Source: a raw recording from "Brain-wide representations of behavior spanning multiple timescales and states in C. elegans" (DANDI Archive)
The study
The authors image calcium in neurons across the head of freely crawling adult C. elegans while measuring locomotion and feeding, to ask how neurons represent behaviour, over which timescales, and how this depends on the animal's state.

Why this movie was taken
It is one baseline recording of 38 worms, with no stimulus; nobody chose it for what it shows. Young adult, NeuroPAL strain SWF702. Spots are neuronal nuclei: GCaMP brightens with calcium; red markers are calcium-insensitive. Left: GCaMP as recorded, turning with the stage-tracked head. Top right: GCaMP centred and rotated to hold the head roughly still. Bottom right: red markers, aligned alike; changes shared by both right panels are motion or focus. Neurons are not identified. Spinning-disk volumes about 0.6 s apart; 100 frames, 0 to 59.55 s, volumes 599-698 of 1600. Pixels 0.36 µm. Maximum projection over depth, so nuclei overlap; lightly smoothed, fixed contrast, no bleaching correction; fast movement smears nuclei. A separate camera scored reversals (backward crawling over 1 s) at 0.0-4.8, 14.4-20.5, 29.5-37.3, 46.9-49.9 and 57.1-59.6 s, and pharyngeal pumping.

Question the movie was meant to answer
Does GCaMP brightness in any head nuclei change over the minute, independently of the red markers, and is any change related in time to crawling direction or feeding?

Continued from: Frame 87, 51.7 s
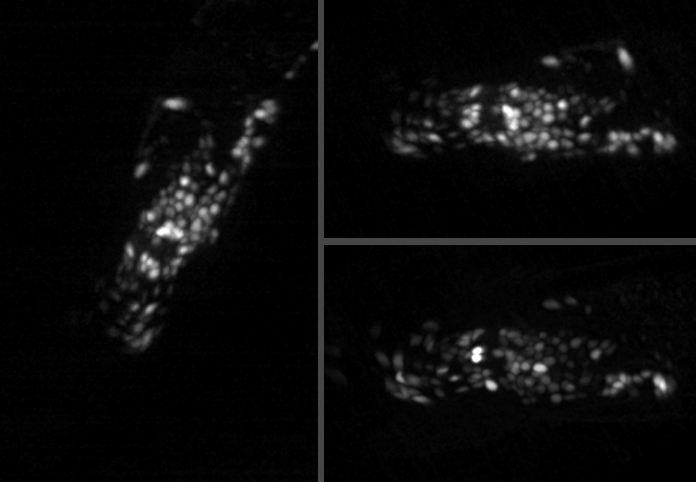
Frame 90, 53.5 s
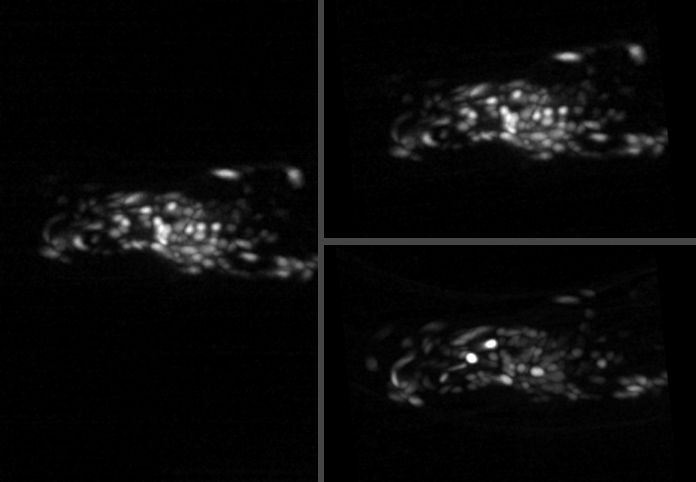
The worm is still crawling forward, and its neurons complete the switch. The isolated nucleus's GCaMP-to-red ratio rises by more than 40% between 51.7 and 53.5 s, close to its highest values, while the nucleus ventral to the two strongest red nuclei falls by nearly half. This is the fourth forward run in which they diverge.

The nucleus on the ventral edge beside the presumed nerve ring shows at most a slight GCaMP rise, 3.6 s into this run. Its response therefore differs greatly between runs, unlike that of the isolated nucleus, so direction alone does not set it.

Head and neck muscles run quickly from the dorsal half of an undulation into the next ventral half. At 52.3 s the presumed ventral cord angles dorsally behind the head. By 52.9 s the nose region tips ventrally and the head arches over the nerve-ring region, then by 53.5 s that arch partly flattens. Ventral muscle has probably taken over near the nose, although nuclei there streak into curves in both channels at 53.5 s, so their brightness is unreliable. The isolated nucleus lengthens in both channels, as stretch on the outer side would produce. The swelling behind it remains bright more than 3 s after the reversal, so it is not a brief reversal-linked signal.

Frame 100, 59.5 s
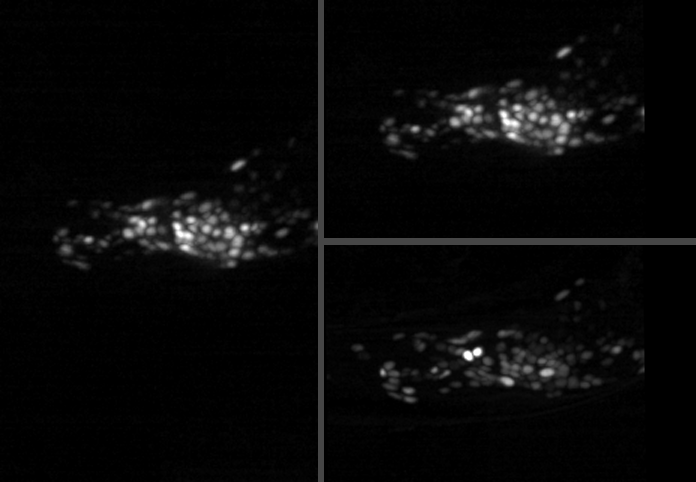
The worm crawls forward until 57.1 s, then reverses, and its two direction-related neurons change over for the fifth time. The isolated nucleus's GCaMP-to-red ratio peaks near 54 s and falls by about a third by 59.5 s. The nucleus ventral to the two strongest red nuclei reaches a minimum at 55.9 s and doubles by 59.5 s. As before the previous reversal, both turn a second or so before the scored switch, when mean forward speed has already dropped.

The nucleus on the ventral edge beside the presumed nerve ring does not light up again. The GCaMP-bright nucleus near there at 54.7-58.3 s lies behind the strong red nucleus rather than in front of it, so it is a different cell. The swelling behind the isolated nucleus reaches the edge of view by 54-55 s and is lost, so its disappearance says nothing about calcium.

The head swings quickly by 54.1 s, forms a shallow ventral arch, then flattens by 57.7 s as the worm backs up. By 59.5 s the neck bends dorsally, consistent with dorsal muscle contracting. The central clump stays bright, at the display ceiling. The worm pumped at a nearly constant 1.5-1.9 per second over these last twelve seconds, so nothing here can be tied to feeding.

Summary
The worm's head ganglia turn sensory and internal signals into commands for backward crawling, forward crawling and bending. Muscles carry these out, while calcium in each neuron reports part of its activity. Over the minute the worm made five scored reversals, one already under way at 0.0 s and the last running to the end. Between them it crawled forward with head-to-tail undulations. Deep, probably ventral bends accompanied the reversal ends at 20.5, 37.3-39.7 and 49.3-50.5 s, then opened without tightening.

No broad group of neurons visibly switched with direction, but two single nuclei did so every time. The isolated dorsal nucleus gained calcium in all four forward runs and lost it in all five reversals, its GCaMP-to-red ratio swinging about twofold. A nucleus just in front of the presumed nerve ring, ventral to the two strongest red nuclei, did the reverse, ramping up about twofold in each reversal while red stayed flat. A nucleus on the ventral edge beside the ring brightened strongly 3-4 s into the second and third forward runs, weakly in the first and hardly in the fourth, and faded gradually in reversals. One of the foremost nuclei doubled once, at 34-38 s. Another, midway to the ring, rose about threefold between the first 20 s and 41 s and stayed bright in both directions. The central clump stayed bright throughout, but at the display ceiling, where changes would not show.

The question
Yes. At least two nuclei change GCaMP independently of the red markers and in time with crawling direction. The isolated nucleus's ratio correlates at about 0.8 with crawling velocity 1.8-3 s earlier, and the pre-ring nucleus at about -0.7; accounting for head and neck bend hardly alters either. Both lag the scored switch by one to three seconds after reversals, as slow nuclear calcium would, and turn slightly before the last two reversals, when the worm was slowing. The ventral-edge nucleus also changes calcium, but its size varies too much between runs to be set by direction alone. The two other rises are not repeated with direction. Identities are unknown, and crowding could hide many more. Pumping stayed between 1.1 and 1.9 per second in 6 s averages, too narrow a range and too coarse to show a link to feeding.

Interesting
1. The isolated nucleus may be RID, an unpaired dorsal peptidergic neuron that rises in forward crawling, lags the velocity rise and falls in reversals (PMC5120884); a dimmer red-marked neighbour just behind it may be ALA. I am confident of its link to direction, moderately of the name. In another worm (rec_16049369) a similarly placed dorsal nucleus stayed bright into a reversal and dimmed during forward crawling, so either that is a different cell or the link varies. Identify both by NeuroPAL and compare their ratio with velocity over all 1600 volumes.

2. The pre-ring nucleus ramps through each reversal rather than jumping, and reached its highest level in the longest one. It could carry reversal duration as well as direction; with five events confidence is low. Identify it (AVA, AVE, AIB and RIM are candidates) and regress its level on time since reversal onset and on speed.

3. A GCaMP-bright, red-poor swelling on a thin process appears abruptly at 48.7 s behind the isolated nucleus, at a place in view and dark 0.6 s earlier, and persists for over 5 s. A similar dorsal, red-poor spot appeared as suddenly in rec_16049369 during forward crawling, so it is probably not reversal-linked. It could be a calcium event in a process or another cell, or tissue moving into depth. Confidence is low. Trace it through depth, check for autofluorescence in worms without GCaMP, and co-label membranes.

4. The isolated nucleus is rounder at 16.8 and 35.5 s than usual, in both channels. Muscle contraction may deform neuronal nuclei, though rolling or tilting could mimic it, and motion smear lengthens it at 0.0 s. Measure 3D nuclear shape against local curvature, and repeat in paralysed worms bent passively.

